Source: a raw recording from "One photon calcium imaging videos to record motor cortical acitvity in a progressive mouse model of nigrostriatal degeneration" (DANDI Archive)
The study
MitoPark mice progressively lose nigrostriatal dopamine neurons. The authors imaged primary motor cortex (M1) repeatedly in MitoPark and control mice at several ages, during a reach-to-grasp task.

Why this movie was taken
It is one session of that longitudinal collection, not chosen for what it shows: MitoPark mouse ncb2752, 20-week age point, freely moving. Viral GCaMP6f (CaMKII, excitatory neurons) brightens as calcium rises when a neuron fires. Cells are listed as layer 5 corticospinal, seen from the side through an implanted prism lens with a head-mounted one-photon microscope at 20 Hz. Left: fluorescence, with out-of-focus glow; any blood vessels look dark. Right: same field, local dF/F minus its 25 px blur, zeroed at each pixel's 25th percentile; active neurons flash bright. Field-wide changes are removed there, and motion or vessel-width changes can leave edges. The clip is a 59.45 s excerpt (raw frames 20401-21597 of 25752), 7 raw frames averaged per frame (0.35 s), which blurs fast events. No motion or bleaching correction. Reach times and scale are not given; the picture may be rotated or mirrored.

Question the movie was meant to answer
What activity do these M1 neurons show at this age in a MitoPark mouse, and how does it compare with other ages and with controls?

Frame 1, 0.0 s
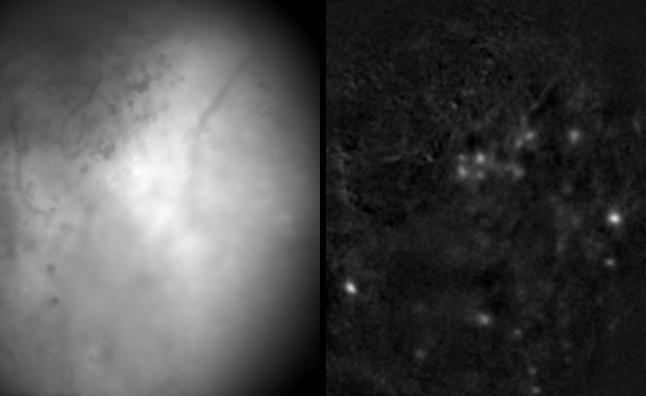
These are excitatory neurons of primary motor cortex, listed as layer 5 corticospinal cells, whose axons carry motor commands toward the spinal cord. They combine input from other cortical areas, upper layers and motor thalamus. When one fires a burst, calcium enters through voltage-gated channels, GCaMP6f brightens within tens to hundreds of milliseconds, and the signal fades as calcium is pumped out.

In MitoPark mice the mitochondrial defect lies in dopamine neurons, so M1 cells should be affected indirectly, through altered basal ganglia output to thalamus and loss of cortical dopamine. In other work, these mice are clearly motor-impaired by about 20 weeks. The session asks what firing remains or changes at this age; one clip cannot show a difference from controls.

At the start, activity is sparse: roughly a dozen compact, soma-sized spots stand above their own baselines while most of the field is quiet. Several active cells sit close together near the middle of the field, with a pair beside the dark vessel, and the strongest signals come from two isolated neurons on opposite sides. The neighbours may share input, but one frame cannot show that. The thin streaks along vessels are probably movement or vessel-width changes, not firing.

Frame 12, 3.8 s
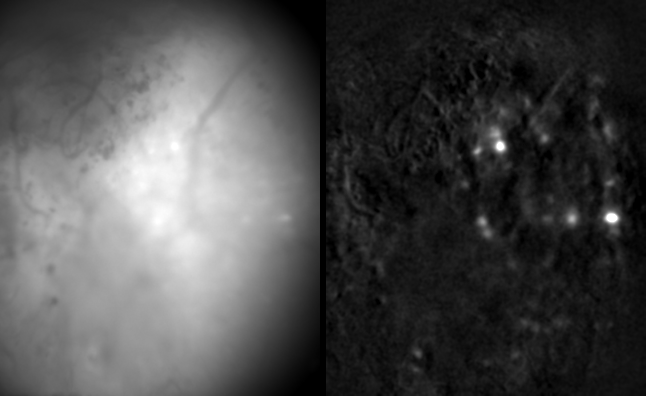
Activity passes from one set of excitatory neurons to another while total activity stays sparse. The strongly active neuron near the edge of the field keeps brightening through 3.8 s, more than doubling its signal. GCaMP6f signal from a brief burst should fall within a second or two, so nearly four seconds of rise probably means repeated firing, with calcium entering faster than it is cleared. The other strong neuron, across the field, falls by more than half within about 2 s, as expected when firing stops or tapers.

In the central group, one cell peaks near 0.7 s and fades as a close neighbour rises from about 1 s, dips slightly at 2.8 to 3.1 s, then becomes the brightest of the group by 3.5 to 3.8 s, probably a second burst. It also stands out in the raw fluorescence, and its rise survives correction for tissue movement. Neighbours can thus be active at different times, which weakens the idea of one simple shared input. Whether this sequence accompanies a reach is unknown.

The tissue shifts slightly from 3.5 s, which strengthens the vessel outlines, so faint new spots beside them are uncertain.

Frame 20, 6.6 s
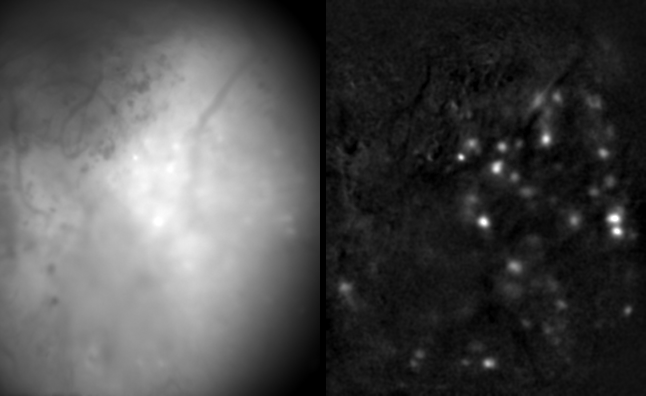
The active population is growing: excitatory neurons join one after another over about 2.5 s, until well over half as many again stand above baseline as in the first seconds, and the number of strongly active cells roughly triples. A cell far from the central group rises from about 4 s. By 4.9 s a neuron touching the active edge cell has joined it. Others follow between 5.2 and 6.3 s.

Most recruits stay bright for a second or more, although that alone could be the tail of one strong burst. In the central group, the neuron that took over around 3.8 s peaks near 4.5 to 4.9 s and dims as a close neighbour climbs to its maximum near 6 s, another change of leader within overall growth. The staggered onsets could come from a rising drive from thalamus or cortex reaching cells with different thresholds, or from separate inputs; a reach cannot be confirmed.

The tissue is displaced from 3.5 s and snaps back at 6.6 s. This exaggerates the number of faint spots near vessels at about 5.2 to 6.3 s, but the recruitment itself is real, because most of the bright somata remain after the tissue returns.

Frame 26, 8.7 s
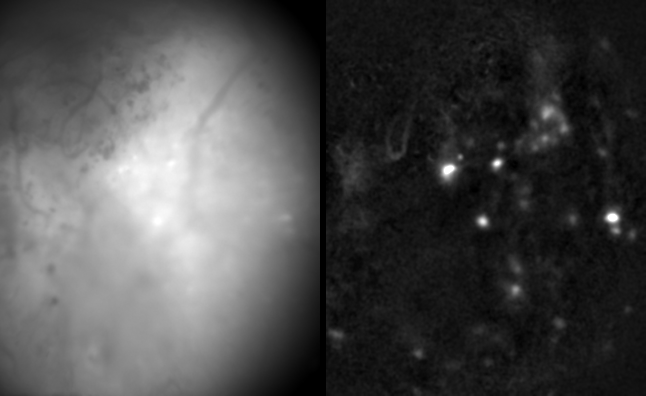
The broad recruitment is ending, and M1 activity is concentrating in fewer excitatory neurons. Many somata dim between 6.6 and 8.0 s, a gradual decline that fits reduced firing plus calcium clearance and GCaMP6f decay. Any shared drive may be weakening, but not uniformly: in the touching edge pair, one cell reaches a trough near 7.0 to 7.3 s and then climbs strongly again while its partner fades, so they are probably two separately firing neurons, and the climbing cell has entered a second bout of firing.

Another neuron, beside the central group, joins at 7.0 s and climbs for nearly 2 s to become one of the brightest, also standing out in raw fluorescence. So slow a rise suggests repeated spikes adding calcium faster than it is removed. A nearby central cell peaks around 7.7 to 8.0 s and then dims, while the one that dominated at 6.3 s dips and partly recovers.

Next to the large vessel, a compact soma gives way by 8.4 s to a cluster of small spots in a diffuse glow, perhaps several cells or active dendrites. The vessel loop outlined at 8.7 s is not firing.

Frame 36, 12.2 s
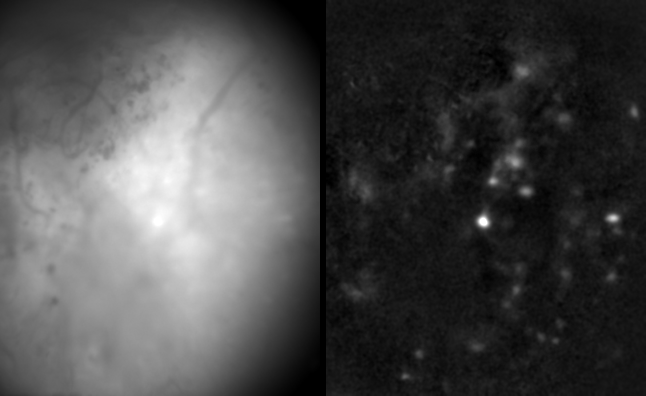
M1 activity is changing hands again rather than simply dying down, so the narrowing to fewer cells seen at 8.7 s was temporary. Of the strongest neurons then, one beside the central group dims over about 3 s and is near baseline by 12.2 s; so slow a fall suggests that its firing tapers. The edge cell reaches a second maximum near 9.4 s and then declines steadily to about half by 12.2 s. The cluster by the large vessel breaks up cell by cell, its members peaking between 8.4 and 10.1 s.

Away from the group, a neuron rises from 8.4 s, becomes strong near 9.4 s and fades over the next 2 to 3 s. Meanwhile, several closely spaced central neurons rise from about 10.5 s, dimmer than the cells they replace, suggesting fewer spikes or somata deeper in the tissue. One nearby neuron stays active throughout and is the brightest by 12.2 s, also standing out in raw fluorescence. Such different time courses suggest cell-specific inputs on top of any shared drive.

Faint curved streaks running from this neuron at 9.8 to 11.5 s could be active dendrites or a vessel edge.

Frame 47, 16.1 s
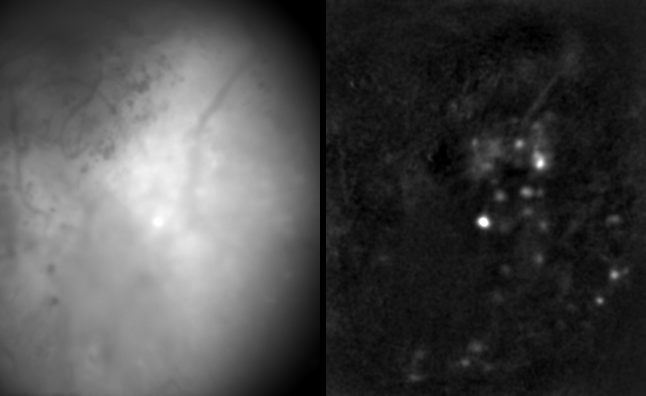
M1 activity is now centred on the central group, where excitatory neurons come and go around one that stays on. That neuron stays among the brightest for the whole 4 s, in raw fluorescence too, so it is probably still firing repeatedly. Abnormally high resting calcium is a less likely alternative, and the clip cannot tie it to the MitoPark state.

A close neighbour jumps up by 12.9 s, peaks at 13.3 to 13.6 s at a similar strength, then dims to about a third by 16.1 s, as expected if a strong burst tapers off. A second cell, beside the vessel, peaks around 14.0 to 14.7 s. A third rises from 13.6 s, dips near 15 s and rises again to become the brightest of the three by 16.1 s, so it probably fires two bursts. These staggered peaks again favour cell-specific input over one common pulse.

A diffuse glow develops around the last two from 13.6 s, probably from out-of-focus somata or active dendrites and axons. Meanwhile the edge cell fades almost to baseline, ending its long active period, while two other cells near that edge brighten by 16.1 s. The straight streak follows the vessel and is not firing.

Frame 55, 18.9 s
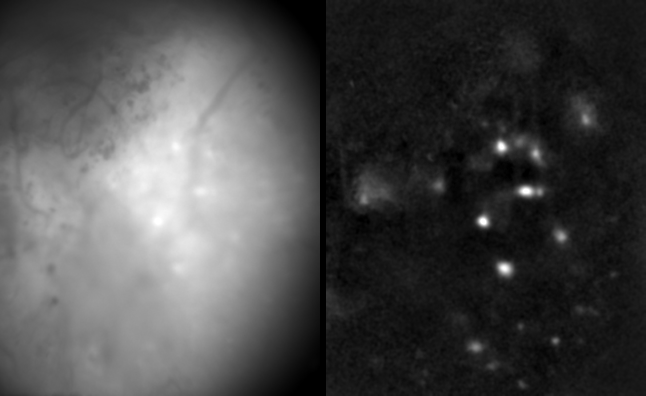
M1 activity passes through a lull, then a small group of excitatory neurons brightens within about a second. By 17.1 s the vessel-side cell that led the last group has dimmed, and the two near the field edge, which peaked at 16.4 s, then fade too. The persistent neuron also weakens modestly until about 17.8 s and then recovers, so its calcium is not simply stuck high, which favours varying firing.

Between 17.8 and 18.9 s two central neurons brighten sharply, while a third below them, already modestly active from 17.1 s, intensifies. All three stand out in raw fluorescence by 18.9 s. The two central cells are not newcomers: one led the group around 4 to 5 s and the other peaked near 13.3 s, so neurons that fell silent are being called back. A few other cells elsewhere start at about the same time. A shared excitatory drive from thalamus or other cortex could do this, but so few coinciding onsets can also occur by chance, and a reach remains unconfirmed.

Broad glows appear on both sides from about 17.5 to 17.8 s while the tissue is nearly still, so they are probably out-of-focus cells or neurites. Dark gaps between bright somata may come from background subtraction and do not show inhibition.

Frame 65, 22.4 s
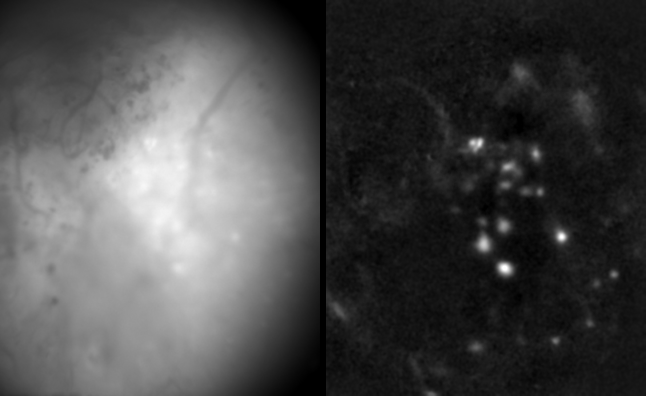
The group of excitatory neurons that brightened together comes apart, each cell decaying on its own schedule while neighbours replace it. The upper central neuron and one lower in the group fall by about half or more by 20.6 s, consistent with firing stopping and calcium being cleared. Another falls more slowly, and its touching partner becomes the brighter of the two by 21.7 s, so they are probably separate cells. Any shared drive at 18.5 s must thus have been brief, with local or cell-specific input shaping what followed.

A neuron near the long vessel takes over the upper group, strongest at 19.6 s and still high at 21 s. Beside the fading lower cell, one neuron rises from 19.9 s and holds, and another climbs from 20.6 s to 22.4 s. A neuron to one side strengthens by 21.3 s and stays high, while the brightest lower soma remains active throughout, suggesting repeated firing.

By 22.4 s a tight cluster beside the vessels is bright, visible in raw fluorescence too. It began to rise at about 21 s, while the tissue was nearly still, so it probably reflects firing, although the curved vessel edges at 22.4 s may add to its split shape.

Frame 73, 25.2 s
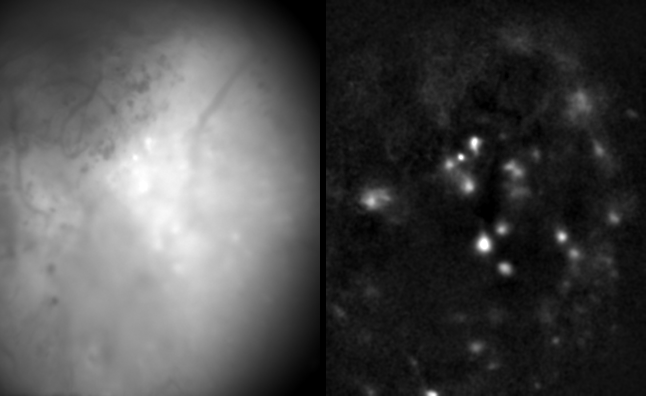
M1 activity spreads to new excitatory neurons beside the vessels while several leaders change. The cluster seen at 22.4 s was real activity at least in part: one compact soma stays bright to 25.2 s, after the curved vessel edge has gone. Its split shape disappears by 23.4 s, either because tissue shifted or because one of two touching cells went quiet.

Next to it, a small spot and a lower soma rise from about 22.8 s, and a third neighbour joins by 24.8 s. The spot, also visible in raw fluorescence, could be a small in-focus soma or a dendrite. Such stepwise recruitment could come from a locally shared input reaching cells with different thresholds. In the central group, a neuron that also led at 0.7 s peaks again near 23.4 s and then halves by 25.2 s.

Lower in the group, the long-active neuron peaks at 23.1 to 23.4 s and then dims while the one above it climbs to become the brightest, suggesting their firing rates diverge.

Far from the group, a broad patch rises from 23.8 s to a strong signal by 24.8 s, probably several cells or out-of-focus neurites. Its gradual onset favours calcium over movement, although a vessel outline at 24.8 s may distort its shape.

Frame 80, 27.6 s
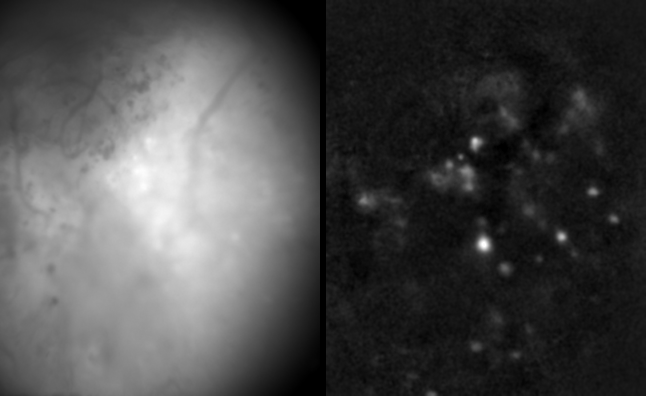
M1 activity is thinning out: most excitatory neurons dim over about 2 s while the neuron that became the lower group's leader keeps firing. It reaches a second maximum near 26.6 s and is still the brightest at 27.6 s after losing about a quarter of its signal, while its neighbours above and below fade. Across the vessel-side gap, a small cluster dims by 26.6 s, and the far broad patch declines after about 25.7 s. These staggered declines fit firing tapering cell by cell, with calcium clearance and GCaMP6f decay slowing the fade.

Recruitment has not stopped. On the opposite side, the edge neuron that was so active in the first ten seconds fires again, peaking near 25.9 s. A cell near it appears by 26.6 s, peaks near 26.9 s and is already fading at 27.6 s, suggesting a brief burst. Their different peaks suggest partly different input.

In the vessel-side cluster, the small spot loses half its signal by 26.6 s, sooner than the compact soma, which is less reduced. Meanwhile a glow spreads around the lower cells, probably from neurites or out-of-focus somata. The broad haze near the long vessel could reflect deep activity or a vessel change.

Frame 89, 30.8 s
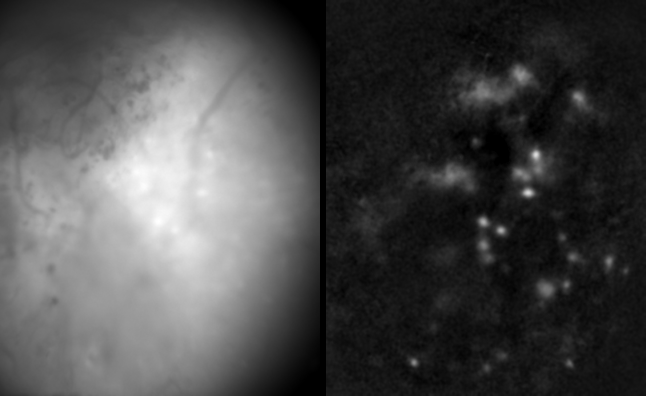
The thinning of M1 activity reverses as excitatory neurons are recruited in two places while earlier leaders quieten. In the lower group, the leader continues the decline it began near 27 s. The cell directly above it, the same neuron that stayed on around 12 to 16 s, switches on from about 28.3 s and is the brighter by 29.0 to 29.4 s. A third neighbour climbs until about 30.4 s, and a fourth appears beside the old leader. The leader's slow decline suggests tapering firing, and the staggered onsets could reflect shared local input reaching cells with different thresholds, or separate inputs.

Beside the long vessel, one neuron rises in two steps, from about 28.3 s and again from 29.7 s, and is strong by 30.1 s. A second, a cell that also fired near 13 and 19 s, appears below it by 30.1 s and intensifies by 30.8 s, with both standing out in raw fluorescence, so their firing is well supported. Across the gap, the compact soma fades over about 2 s, while the cells below it dim and then give way to a diffuse glow, probably neurites or out-of-focus somata.

A broad patch above strengthens sharply between 30.1 and 30.8 s. The tissue stays nearly still then, which favours deep activity, although a vessel change remains possible.

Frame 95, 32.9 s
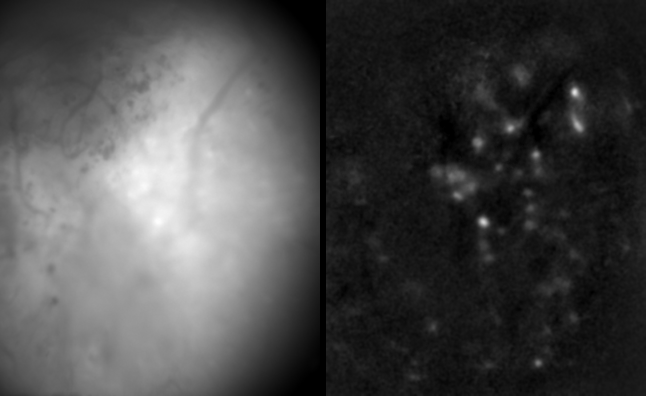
M1 activity moves on again: one excitatory neuron in the lower group leads while most of the previously active cells quieten. It is the cell that switched on above the old leader near 28.3 s; it strengthens further until about 32.5 s, stands out in raw fluorescence and is still bright at 32.9 s, so it probably keeps firing, whereas its side neighbour fades steadily.

Beside the long vessel, the upper neuron peaks by about 31.5 s and then declines. The one below it dims throughout, as two fainter cells appear beneath it at about 32.2 and 32.5 s. Farther along, an isolated neuron strengthens until about 32.5 s, when an elongated signal appears below it and brightens. This could be a soma with a dendrite, but the vessel's dark edge sharpens at the same time, so a vessel change may contribute.

The broad patch above fades smoothly after 31.1 s, which modestly favours deep activity over an abrupt tissue shift. Across the gap, the diffuse glow brightens until about 32.2 s, then resolves into several spots, suggesting clustered somata, though a focus shift could also sharpen them.

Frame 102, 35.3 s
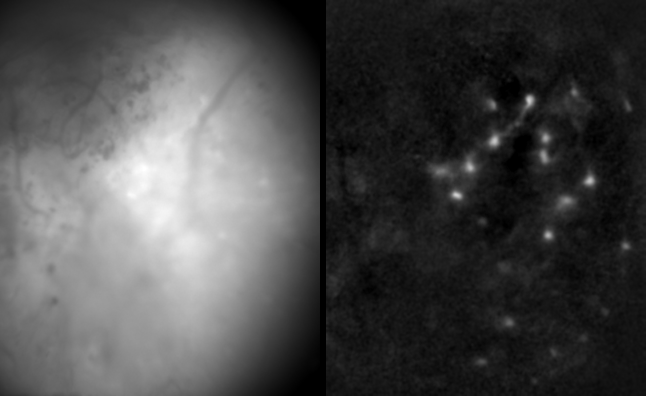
M1 activity relocates again: the lower group's leader stops dominating, and a new set of excitatory neurons switches on across much of the upper field. The leader is already fading at 32.9 s and has lost nearly half its signal by 33.6 s, as a cell above it, one of the spots in the clustered glow, brightens and becomes the strongest by 34.3 s, then slowly declines. Its compact signal, also visible in raw fluorescence, supports clustered somata there; a neighbour joins at 35.3 s as the surrounding glow weakens.

Beyond the long vessel, the isolated neuron and the elongated signal below it dim over about 1 to 2 s, which suits a soma and its dendrite but also two cells losing a shared input. Other neurons nearby come on between about 34.3 and 35.0 s and hold, stepwise recruitment that may again reflect shared drive with cell-specific thresholds.

On the vessel's other side, two compact cells rise in step from about 33.9 s, with a thin beaded line between them. The shared time course and the line fit two parts of one active neuron, such as a soma and dendrite, or two cells driven together; the line runs parallel to the vessel, so an edge may contribute.

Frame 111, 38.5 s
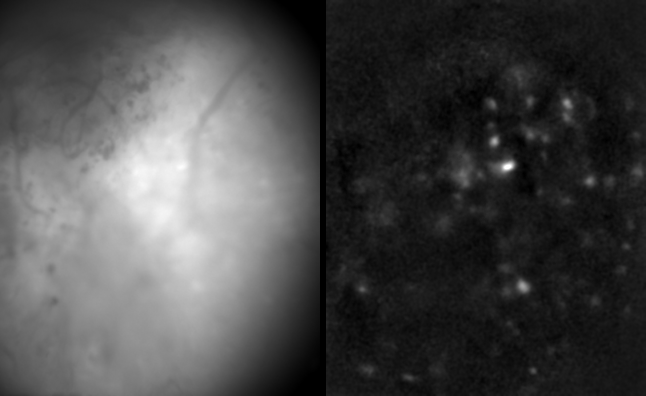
M1 activity dissolves into weaker, scattered signals while two excitatory neurons switch on strongly. Beside the long vessel, one is faint at 37.4 s and the brightest by 38.5 s; it is the cell that led the central group near 0.7 and 23.4 s, now called back again. The other, far below, rises between 37.8 and 38.5 s, beside a column of cells that brightened around 35.7 to 36.4 s and then faded. Both stand out in raw fluorescence, so their firing is well supported, and both take about a second to rise.

The beaded line recedes toward the upper of its two cells and disappears as that cell dims, which modestly favours an active dendrite over a vessel edge. The two cells it joins reach their maximum together, near 36.8 s, and then part: the upper falls by half within about a second, the lower more slowly. They could be linked parts of one neuron or two cells sharing an input.

In the clustered group, a new leader peaks near 37 s, then gives way to diffuse glow, probably out-of-focus somata or neurites. Beyond the vessel, one neuron strengthens until about 37.8 s as the pair below it fades; the transient arc beside it could be a process or a movement edge.

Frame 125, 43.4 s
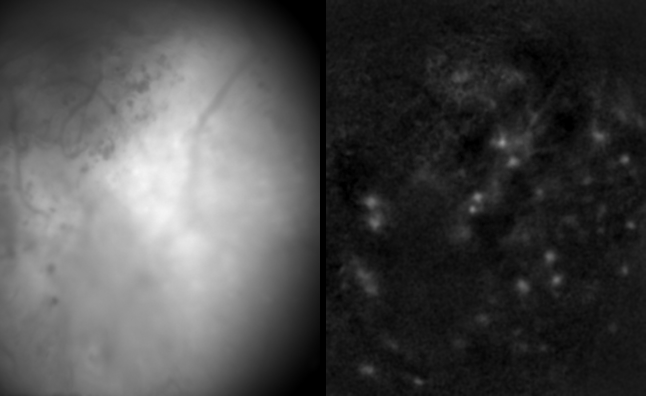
M1 activity sinks to its quietest so far around 40 to 43 s, with only one or two strong excitatory neurons at a time, though some change places and others fire again. The vessel-side leader fades from 38.5 to about 40.9 s as a soma in the clustered glow brightens by 39.2 s and stays strong at 40.2 s, in raw fluorescence too. Its compact peak within the haze supports an in-focus cell there. It then dims as spots below it brighten in turn to 42.7 s, while the other upper cells fade over about 3 s.

Two neurons show repeat activity: one across the long vessel brightens at 39.2 s, dips, then peaks higher near 41 s; the far lower cell nearly fades by 40.9 s and returns at 41.6 s. Renewed input probably drives these second bursts. Two neighbours join the lower cell by 43.4 s.

Vessel streaks and fine ripples from 41.6 s accompany a small tissue shift, so the new pair beside the streak at 43.4 s is uncertain. Across the field, a cell present by 42.7 s, joined by another below, is more likely firing.

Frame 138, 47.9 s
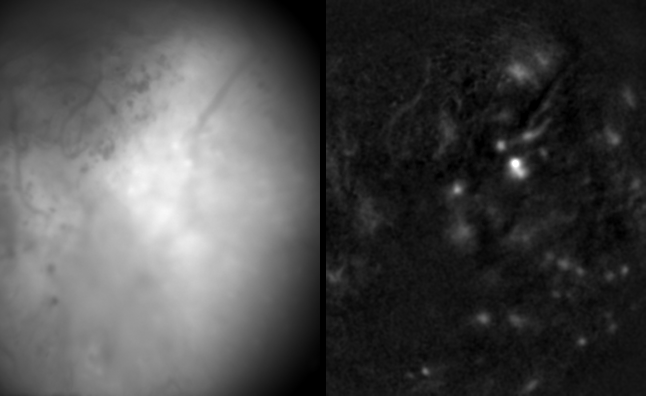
After a small, short-lived revival, M1 activity sinks back into the lull that began near 40 s, then a few excitatory neurons switch on. A neuron in the clustered group surges to a peak near 44.4 s and fades over 2 s, while one in the lower column holds until about 45.5 s. By 46.5 s most of the upper field is dim, apart from weak new cells and a spot at the far lower edge.

Between 46.5 and 47.2 s, three neurons brighten: two beside the long vessel and one in the clustered group. One of the vessel-side pair is a cell that also led at 4 to 5 s and near 18.9 s. A shared excitatory drive could start them, but three coinciding onsets can easily occur by chance, and no reach is confirmed. Their responses soon diverge: the other vessel-side cell keeps climbing while the remaining two dim. A second lobe beneath the leader may be a touching neighbour joining in.

The vessel-side pair occupies the positions of the pair doubted at 43.4 s. Its return, visible in raw fluorescence too, and its faint persistence at 44.8 s without the streak, make real firing likely. Vessel streaks at 47.2 to 47.9 s still suggest movement, so the elongated signal beside the pair and the broad patch above remain uncertain.

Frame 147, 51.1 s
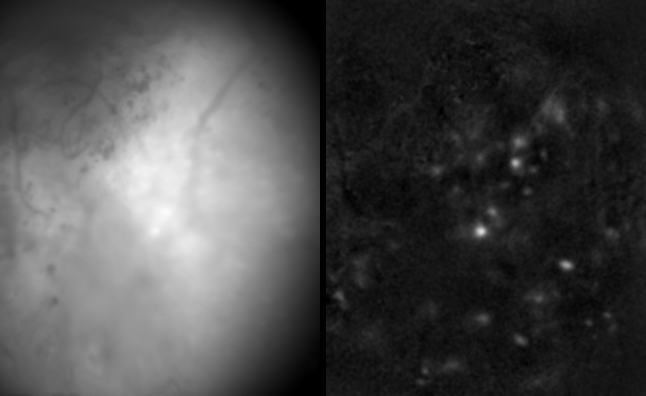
M1 activity disperses from the vessel-side leader to excitatory neurons elsewhere, in steps rather than as another near-synchronous onset. The leader weakens slowly to 51.1 s, suggesting tapering firing, while the lobe beneath it is strong at 48.3 s and dims faster by 49.7 s. That favours a separate touching neuron over one enlarged soma.

A cell just below them comes on by 49.0 s and is weaker by 49.7 s, probably a brief burst. Between 49.0 and 49.7 s, an isolated neuron lower in the field brightens sharply and stays high to 50.4 s, with a faint counterpart in raw fluorescence; another below it strengthens by 50.0 s. In the clustered group, several spots give way to one soma that surges between 50.4 and 51.1 s, clearly in raw fluorescence, so its firing is well supported.

The doubtful elongated signal largely disappears with the vessel streak by 49.0 s, favouring movement over a dendrite. By 49.7 s a compact spot appears above the leader, probably a neuron, but the fan-shaped glow along the vessel could be neurites or a vessel change.

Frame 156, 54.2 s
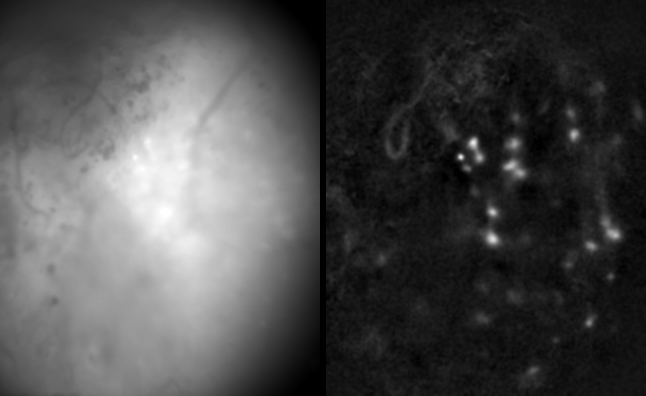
M1 activity builds again: a knot of excitatory neurons near the tangled small vessels is recruited over about 1.5 s, while other neurons come on across the field. Two small cells in the knot appear by 51.8 s. By 53.2 s four compact signals are bright, and they hold to 53.9 s before the lowest weakens. Several stand out in raw fluorescence, so firing is well supported. Two of them, the small spot and the compact soma, were also active together near 24 to 25 s, so this looks like partial reactivation of a local group; their staggered onsets but overlapping plateau suggest shared local input reaching cells with different thresholds.

Leaders keep changing among close neighbours. In the clustered group, the soma that surged at 51.1 s fades by 51.8 s, the cell above it brightens, and a touching neighbour takes over by 53.2 s. Beside the long vessel, an elongated signal, probably two adjoining somata, peaks near 52.5 s and then declines as a cell above it rises. Its brighter part is the neuron that also led near 0.7, 23.4 and 38.5 s.

Beyond the vessel, one neuron switches on by 52.5 s and persists, and a cell near the far edge strengthens to 54.2 s. The vertical glow above it could be a dendrite, but the vessel loop outlined at 54.2 s suggests movement.

